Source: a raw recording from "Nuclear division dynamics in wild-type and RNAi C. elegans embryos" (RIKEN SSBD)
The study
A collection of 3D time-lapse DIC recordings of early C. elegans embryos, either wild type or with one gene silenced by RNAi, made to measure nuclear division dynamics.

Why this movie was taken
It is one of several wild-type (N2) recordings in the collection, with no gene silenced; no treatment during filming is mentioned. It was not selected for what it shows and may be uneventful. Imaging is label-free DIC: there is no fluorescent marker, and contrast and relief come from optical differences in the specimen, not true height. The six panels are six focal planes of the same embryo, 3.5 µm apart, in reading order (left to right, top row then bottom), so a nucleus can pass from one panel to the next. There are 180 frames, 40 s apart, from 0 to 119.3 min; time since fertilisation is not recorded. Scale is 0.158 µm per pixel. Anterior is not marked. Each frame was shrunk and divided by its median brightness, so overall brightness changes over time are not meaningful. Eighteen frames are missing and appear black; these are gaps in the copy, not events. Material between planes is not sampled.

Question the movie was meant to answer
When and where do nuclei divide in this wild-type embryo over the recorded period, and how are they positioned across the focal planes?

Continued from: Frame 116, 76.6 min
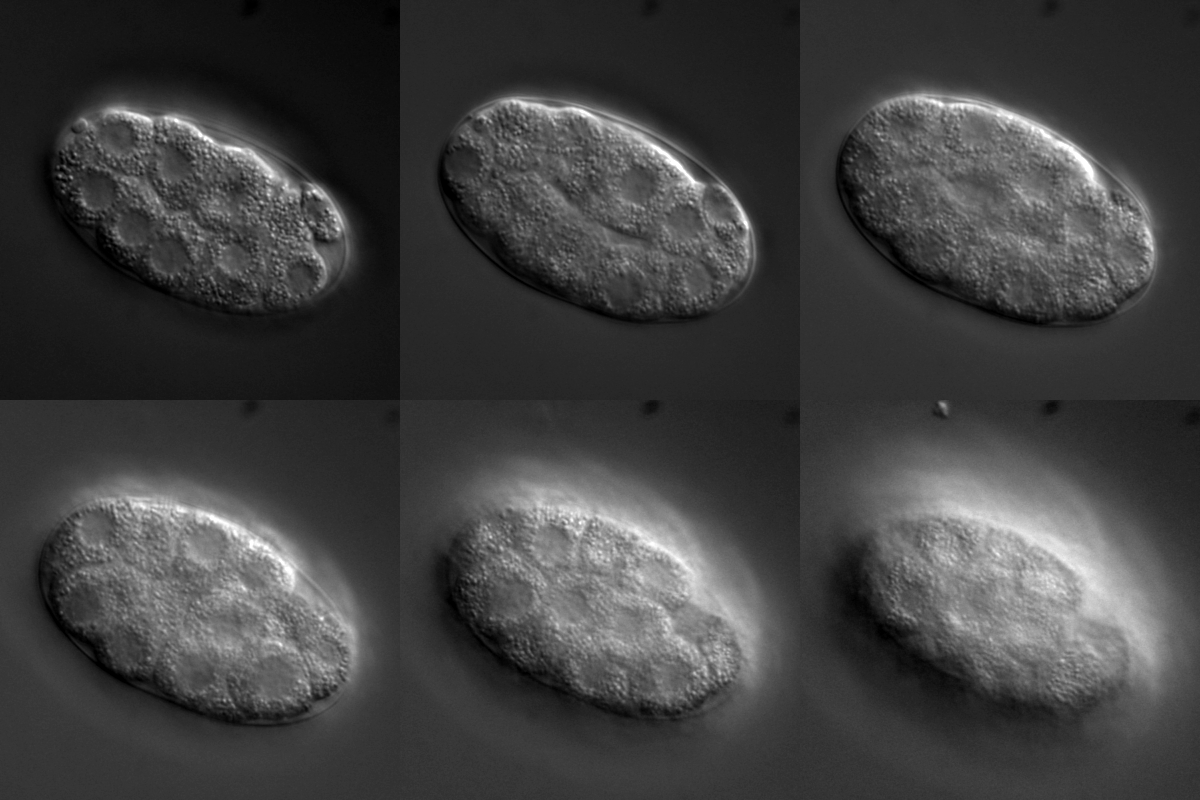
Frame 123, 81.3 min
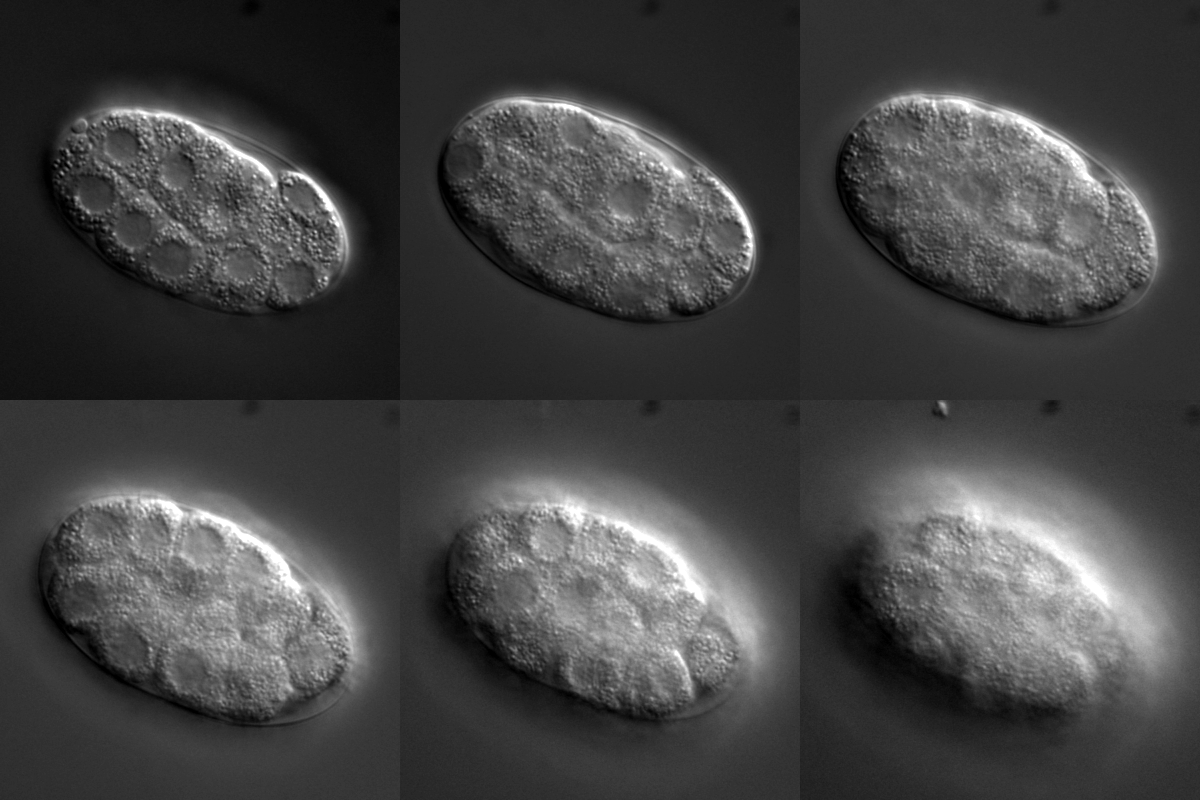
The AB cells remain in interphase while a daughter of C divides, which makes about 27 cells if earlier counts are complete. Its large posterior nucleus, in the fourth and fifth planes until 78.7 min, gives way by 80.0 min to an oblique, elongated granule-poor region, and by 80.7–81.3 min a sharp cleft separates two rounded cells there, each with a nucleus re-forming. Its C sister is not securely traced. C daughters normally divide soon after the MS daughters, as here.

AB nuclei on ABpr's side have become large, crisp discs, probably through continued import, with no envelope breakdown.

The nuclei of Ea and Ep also become clearer in the third plane, and the more anterior one moves about 2 µm toward the embryo's long axis. The small cell that is probably P4 now shows its nucleus in the first plane, while its sister, probably D, rises to the third as the posterior gap closes. This could be early gastrulation, with neighbours starting to cover the gut precursors, but packing changes alone could explain it.

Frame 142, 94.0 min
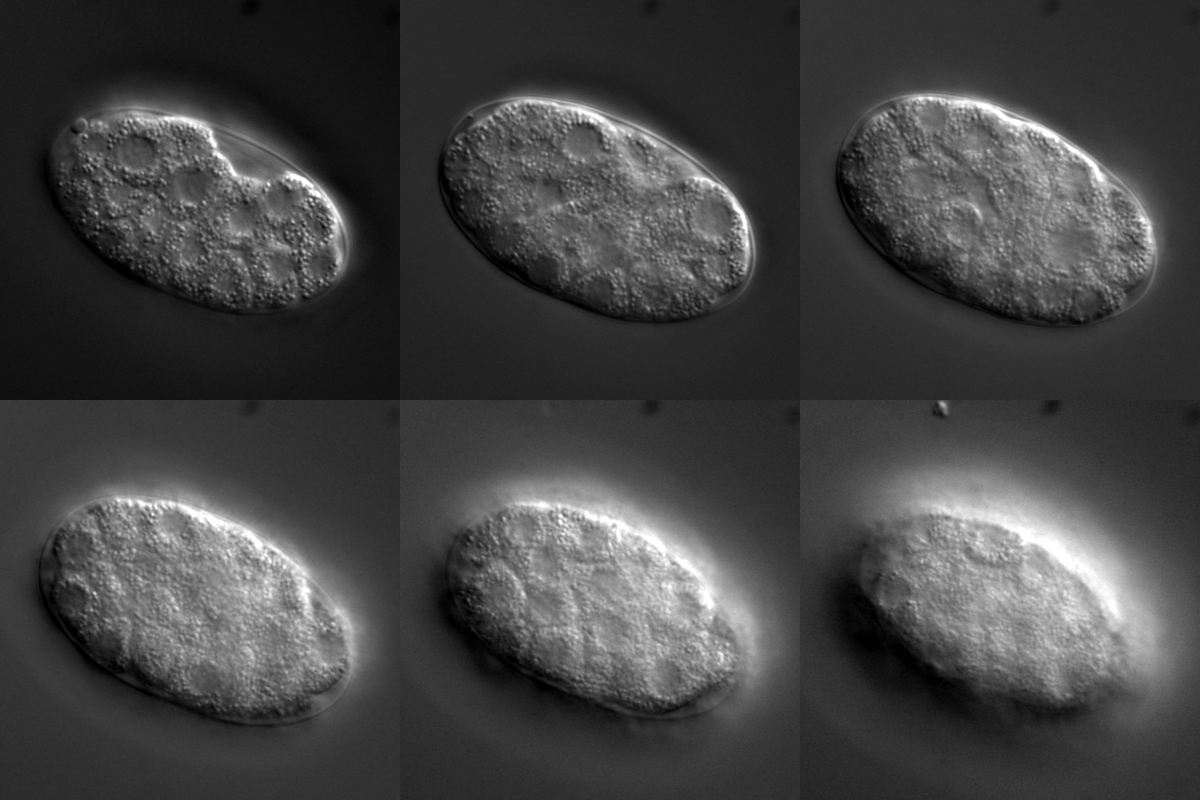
The AB lineage has run another nearly synchronous division, taking the embryo to roughly 43 cells if all sixteen AB cells finished and earlier counts hold. AB nuclei along ABpr's side are still discs at 83.3 min, but their edges fade from about 84.6 min and most are blurred by 86.0 min, as are deep anterior ones. By 90.0–94.0 min smaller nuclei have re-formed, including one inside a rounded deep anterior cell.

Two cells near the first plane keep sharp nuclei throughout, so they are probably MS daughters on their slower clock.

The nuclei of Ea and Ep pass from the second plane to the third by about 90–92 min without shifting much sideways, an inward move of about 3.5 µm. Meanwhile a cleft widens on the nearby surface. This strengthens the case for gastrulation, in which apical actomyosin constriction draws gut precursors inward, though rolling or pressure from dividing AB cells could contribute.

Ea then probably enters mitosis in its deeper position: its nucleus becomes oval at 92.0–92.7 min, and by 93.3–94.0 min no disc remains in the second to fifth planes. Ep's nucleus stays a clear disc in the third.

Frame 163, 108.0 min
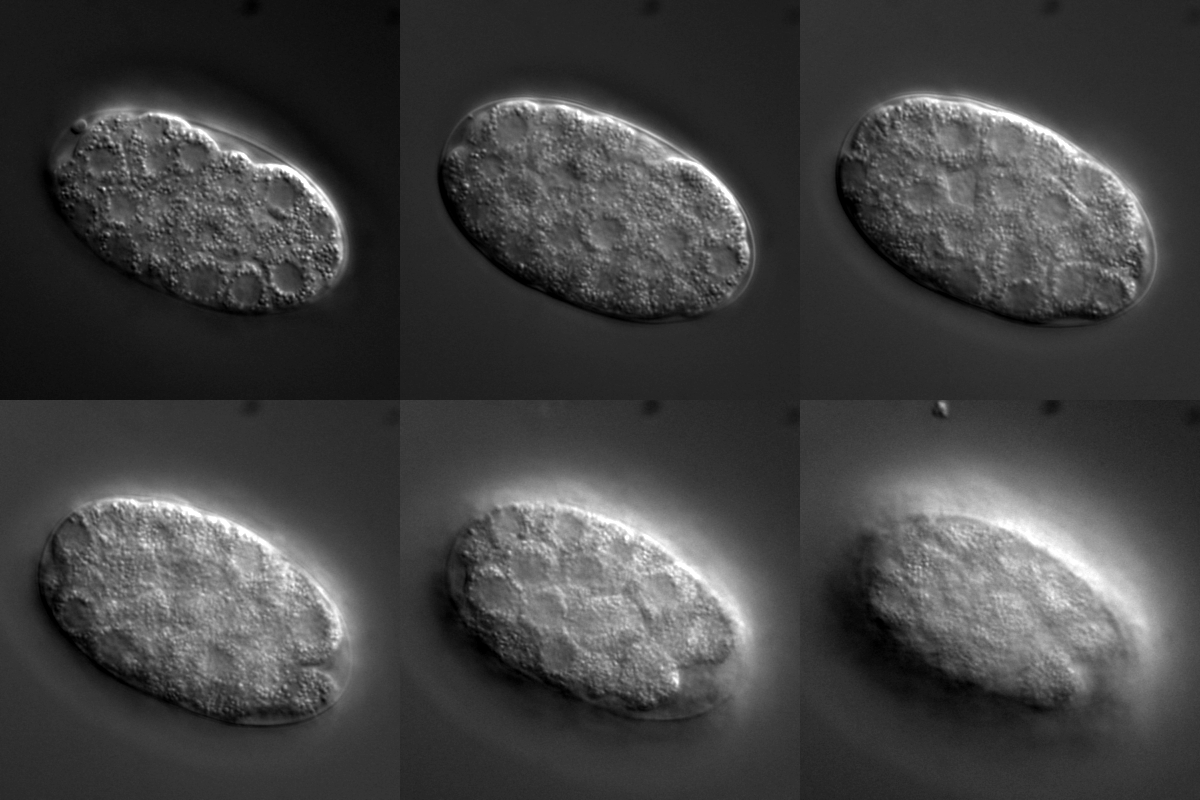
The neighbours of the E daughters are filling the cleft above them, and the MS, E and D lineages divide in quick succession. MS cells round up at 96.0–97.3 min, breaking the notch near the first plane into smaller indentations; the notch becomes much shallower by 101.3 min and is only scalloped by 108.0 min. The two large, sharp MS nuclei beside it are gone, and smaller nuclei lie there instead. This fits gastrulation, in which MS and other neighbours cover the ingressed gut cells, although relaxation after mitotic rounding would also flatten the notch.

Ep's nucleus, a clear disc in the third plane until 95.3 min, becomes an elongated granule-poor region by 96.7–97.3 min, so it has probably followed Ea into mitosis after moving inward; their daughters cannot be traced. The cell that is probably D loses its nucleus at about 96–97 min and a new notch splits it by 98.0 min, while P4's nucleus beside the cleft persists.

Most AB nuclei have enlarged into crisp discs, so that lineage is in interphase. In the fifth plane, two large posterior cells, probably of the C lineage, lose their nuclei at about 106–107 min and cleave by 108.0 min, as the cleft at the posterior shell deepens. If these divisions finish, the embryo has close to 50 cells.

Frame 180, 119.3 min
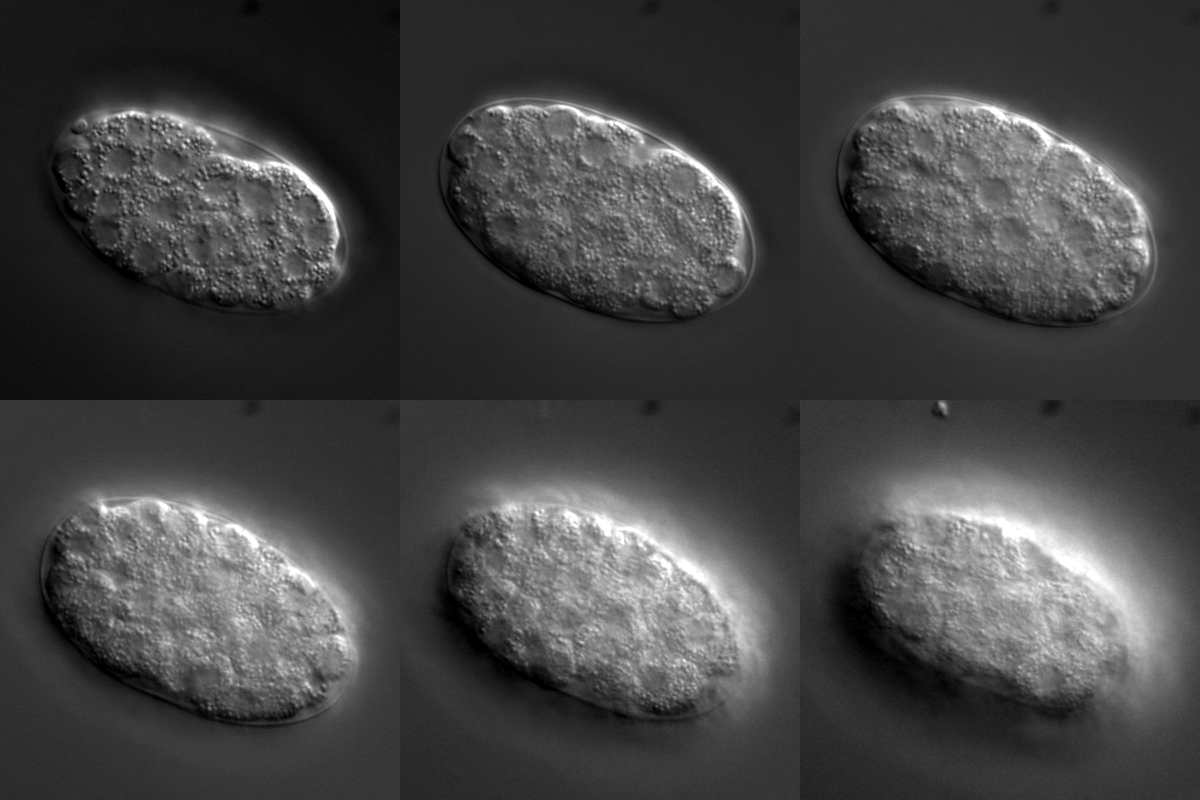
The AB lineage has run another division round, its sixth from AB, with mitosis caught between missing frames. Its nuclei are still discs at 109.3 min, their edges blur by 111.3 min, and at 112.7–114.0 min the cells are rounded with broad granule-poor regions. By 116.0–117.3 min more, smaller nuclei crowd the anterior, and small rounded cells scallop the surface in the fourth and fifth planes. If all 32 AB cells divided, the embryo has roughly 80 cells. Visible mitotic entries at about 17, 31, 45, 62, 85 and 111 min show the AB cycle lengthening as its cells get smaller.

The notch near the first plane has reopened by 116.0 min as one broad step just anterior to the cell that is probably P4, so its earlier flattening did not mean that covering of the gut cells was complete. Renewed ingression, perhaps by MS descendants, or mitotic rounding could explain it.

The posterior cleft in the deeper planes has narrowed, as cells there probably re-spread contacts. A small cell beside the posterior shell rounds up at 114 min and shows a clear nucleus in the second plane, but its identity remains unresolved, and the E granddaughters cannot be followed.

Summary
This wild-type embryo cleaved without growing inside its fixed shell, each lineage dividing on its own clock. The pronuclei met posteriorly, moved centrally and aligned with the long axis by 2.0 min. P0 divided unequally into AB and P1 (furrow from about 5.3 min, complete by 8.7 min). AB began cleaving first, and the embryo had four cells by 22 min. ABa and ABp divided together (30.7–33 min), then EMS (about 35–36.7 min) and P2 (about 39–41 min). Later AB rounds entered mitosis near 45, 62, 85 and 111 min. MS divided at 52–54 min, E by about 55 min, C at 56–58 min and P3 at about 62.6–64.6 min. A C daughter divided at about 80–81 min, and Ea and Ep probably entered mitosis near 93 and 96 min.

From other work, PAR polarity produces unequal daughters with different cycle timing, while cortical actomyosin and adhesion shape their contacts. Here the cells rolled within the shell, one way at 38–46 min and back at 52–54 min, and the probable E daughters moved inward by about 90–92 min, before dividing, consistent with gastrulation. The final count, roughly 80 cells, assumes complete AB rounds.

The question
The movie answers this partly: clearly to about fifteen cells, less securely afterward. Frames from 4.0–22.0 min show the first three divisions. In the third plane at 29.3 min, all four nuclei are visible together. ABa and ABp then divided mainly through the depth, placing daughter nuclei near the first plane and in the fourth to sixth (36.7 min). At 46.0 min the AB cells are in mitosis while MS, E and P3 keep nuclei in the first two planes and C in the fifth. At 68.0 min P3's two daughters lie in the second and fourth planes, and at 91 min both E nuclei lie in the third. By 119.3 min many smaller nuclei are spread across depths, but most AB sisters and the E granddaughters remain untraced. Positions between planes and events in missing frames are lost.

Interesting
1. AB mitotic entries were about 14, 14, 17, 23 and 26 min apart, so lengthening began with the third interval. In other wild-type embryos, AB cycles lengthen between mitoses as cell volume falls (PMC4309120); checkpoint activity or dilution of mitotic activators could be the means. I am fairly sure of the trend in this embryo. Histone imaging in embryos of altered size, or lacking CHK-1, could separate these causes.

2. Nuclei in all four cells shifted by 29.3 min, before AB-daughter envelope breakdown, so anaphase elongation cannot have started this movement. Cortical flow or contact tension might. I am moderately sure it was coordinated, but unsure of its cause. Membrane and myosin markers, with brief myosin inhibition, would test it.

3. The notch over the probable gut cells flattened by 108.0 min and reopened by 116 min, suggesting successive ingressions, or mitotic rounding and relaxation: MS cells rounded as it filled, and AB cells were finishing division as it reopened. The shape change is clear; its cause is uncertain. E- and MS-lineage markers with membrane and apical-myosin labels could distinguish these.

